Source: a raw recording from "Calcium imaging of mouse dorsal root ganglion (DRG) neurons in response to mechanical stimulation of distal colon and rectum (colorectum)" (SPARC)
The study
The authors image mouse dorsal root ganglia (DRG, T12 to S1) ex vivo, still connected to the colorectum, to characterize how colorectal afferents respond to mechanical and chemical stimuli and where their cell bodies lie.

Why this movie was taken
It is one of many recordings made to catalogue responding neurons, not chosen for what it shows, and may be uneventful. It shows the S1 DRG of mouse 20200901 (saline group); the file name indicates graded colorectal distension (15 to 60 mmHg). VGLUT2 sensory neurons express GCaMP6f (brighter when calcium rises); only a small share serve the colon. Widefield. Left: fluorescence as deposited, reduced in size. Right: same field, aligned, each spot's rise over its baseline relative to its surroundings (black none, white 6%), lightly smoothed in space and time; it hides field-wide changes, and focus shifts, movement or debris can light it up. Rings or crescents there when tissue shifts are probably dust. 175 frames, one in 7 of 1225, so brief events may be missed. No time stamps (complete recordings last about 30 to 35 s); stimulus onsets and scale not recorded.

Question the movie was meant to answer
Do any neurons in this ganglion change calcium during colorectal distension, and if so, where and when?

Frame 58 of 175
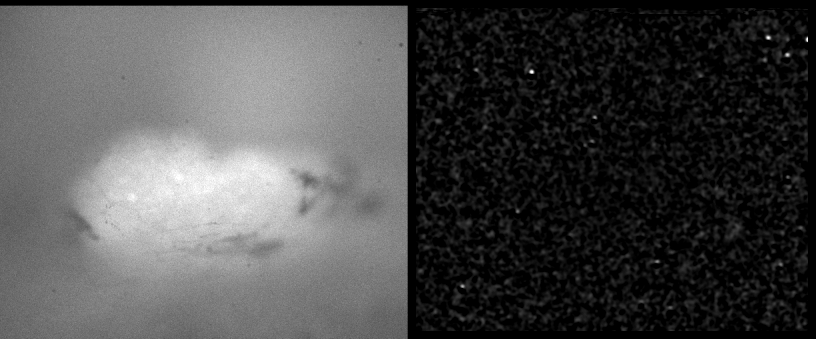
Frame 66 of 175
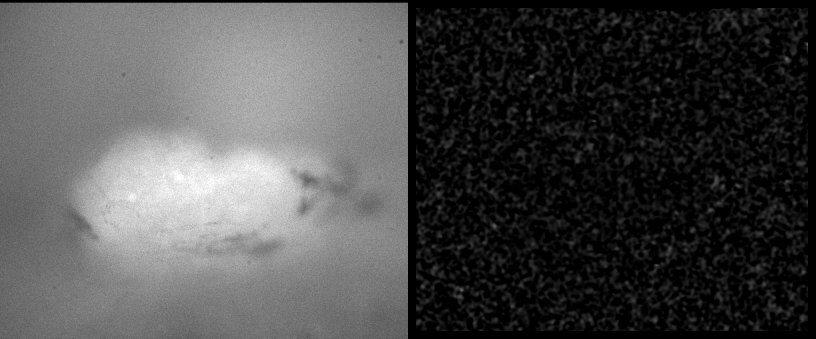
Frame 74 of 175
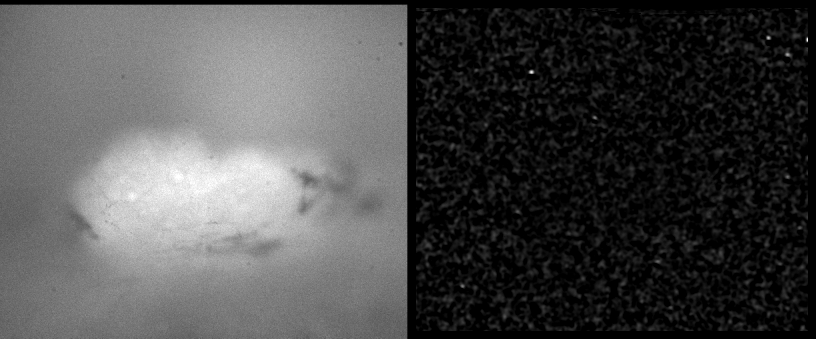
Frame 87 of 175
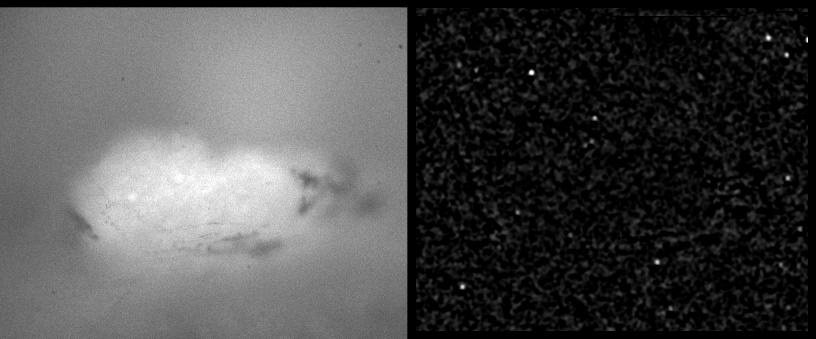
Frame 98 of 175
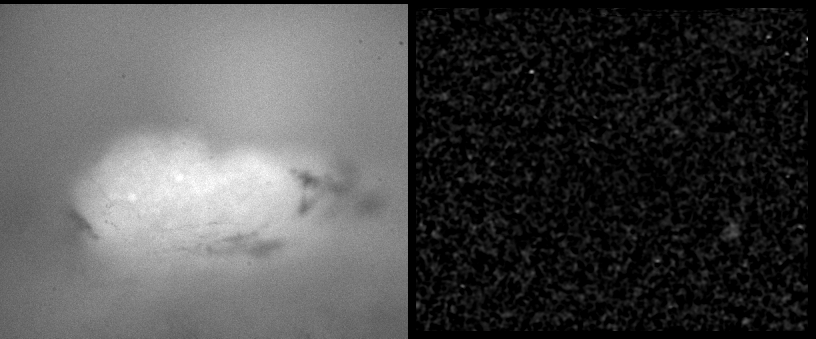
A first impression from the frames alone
One probable neuron strengthens across successive ganglion excursions after staying silent in the first. Seen: no signal in the first excursion (frames 10-31). A patch of about 1% appears late in the second (58-61), builds to about 2.5% in the third (near 95), and peaks at about 4.5% in the fourth (near 121). It keeps its place and is soft-edged and wider than the bright presumed somata. Control against movement: it is bright at frames 101-105, when the ganglion is nearly still and dust and strands are dark, and absent at 74-82 despite displacement. Known: GCaMP6f reports calcium entry during spiking, and high-threshold colorectal afferents respond only to higher pressures. Inference: if the excursions are rising pressure steps, this resembles a high-threshold or sensitising afferent. Another recording of this ganglion showed only a weak rise at this site, so reproducibility is unproven.

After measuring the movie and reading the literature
One nerve cell fires more as colon stretches
In one recording of a mouse sensory ganglion still attached to the bowel, one blurred spot, probably a nerve cell, stays dark during the first of four bowel stretches and brightens in the other three, but a second recording of the same ganglion shows it only weakly and only in the last stretch.

What counts against this comes first. The growth is seen at one site, in one of two movies of one ganglion. There is no pressure log, no shear test, no shuffled order and no full-rate data here. The authors' transient criterion, 3% within 200 ms, is not met in these subsampled frames: the largest one-frame rise is 1.88%.

A high-threshold bowel afferent should stay quiet until the wall is well stretched, then fire more with pressure. One soft spot at the lower right margin of this S1 ganglion behaves so. It is about 12 px wide where two sharp spots are about 7, so I infer a cell body out of focus, though several cells remain possible.

The ganglion is pulled four times. On the unprocessed left panel the spot averages 0.14% in pull 1, 1.30% late in pull 2, 2.27% late in pull 3 and 4.65% at its height in pull 4; none of 300 random sites matches the last three values. It is thus bright in 3 of 4 pulls. But a 0.84% rise just after pull 1 also beats all 300, when alignment is poor. I cannot say whether it is artefact.

Could processing have made it? The right panel's alignment, baseline and smoothing did not create it, since the left panel, which is aligned and reduced but not normalised or smoothed, shows it with four ROI sizes. Alignment error cannot be excluded for the small rises. Keeping one frame in seven could hide or distort brief events, not invent a rise lasting many frames.

Movement is the main rival. Brightness follows displacement overall (r 0.72) and within pulls 2 to 4 (r 0.58, 0.82, 0.46). Yet near rest at frames 98-104 the spot is bright and later dark, and in pull 4 it triples between frames 116 and 120 with under a pixel of change.

Lyr1 shows 0.99% in pull 4 (0 of 300 sites as high) and nothing in pulls 1 to 3 or in the gap before pull 4. So the strongest response repeats weakly, the growth and the persistence do not. Focus differs, so this does not refute the cell.

If the pulls are the published 15, 30, 45 and 60 mmHg steps, this is a textbook high-threshold afferent, a class the same group found commonest in S1, 45.5% of S1 afferents (PMC6513768). Left as new is at most the signal between pulls 3 and 4, seen in 1 of 2 movies. Sensitisation is untested, because order and pressure rise together.

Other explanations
1. Movement or focus lights up a fixed bright object (about 12%). For: brightness correlates with displacement overall (r 0.72) and in plateaus 2-4; sharpness also rises with displacement in Lyr2; displacement plus focus explains 64% of variance. Against: bright at 98-104 near rest and dark there later; about threefold change between frames 116 and 120 with under 1 px change.
2. Sensitisation or wind-up by repeated distension as main cause (about 10%). For: growth with order; signal between pulls 3 and 4. Against: pressure is inferred to rise with order; the between-pull signal is absent in Lyr1.
3. Ongoing or spontaneous activity rising late (about 8%). For: delays of 10-15 kept frames in pulls 2 and 3; signal between pulls; T12 spots brighten in bursts. Against: nothing after pull 4 (frames 140-175).
4. Dust (under 2%). Against: dust is sharp and follows displacement; this spot is broad and moves with tissue.
5. Several overlapping cells or neuropil (about 15%, compatible with the main reading). Widefield blur cannot exclude it.

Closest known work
PMC6513768 (opened; nearest): same group, preparation with L5-S1 DRG, VGLUT2/GCaMP6f and 5-s steps of 15-60 mmHg; 791 afferents, 8.3% in S1, 45.5% of S1 afferents HT muscular, the commonest S1 class. Same: level, stimulus, threshold above 20 mmHg. Differs: another microscope. Left as new: at most the signal persisting between pulls 3 and 4, which the passages I read do not describe and Lyr1 does not show.
PMC7991386 (opened): same rig and class definition.
PMC3791392 (opened, a check, passages only): maintained stretch evokes maintained calcium discharge in rectal afferent endings in mouse colon with L6-S2 DRG removed. Same: stretch-driven calcium in rectal afferents. Differs: endings, not cell bodies; no stepped pressures in passages read.
PMC11017743 (search result only, not opened): spontaneous DRG activity by in vivo GCaMP6s imaging; bears on rival 3.

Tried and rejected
Correlating the Lyr1 field with the main trace: r about 0.57 at the matched site over the whole movie, but many pixels reach that and within plateau 4 r is 0.04-0.10, so no burst-by-burst repeat. A whole-field null was inflated by borders (site below its 99.5th percentile in most bright epochs) and was replaced by masked and random-ROI nulls. One script failed. A check split the L6 20200612 movie wrongly (panels are stacked); redone in a check, so its a check peaks are withdrawn. Its displacement measure is also unusable for T12. My first report called the excursion-1 bumps not significant; a check shows the frame 33-40 rise is, on the left panel. Spots near (206, 220) and at the right edge at frame 102 were not pursued.

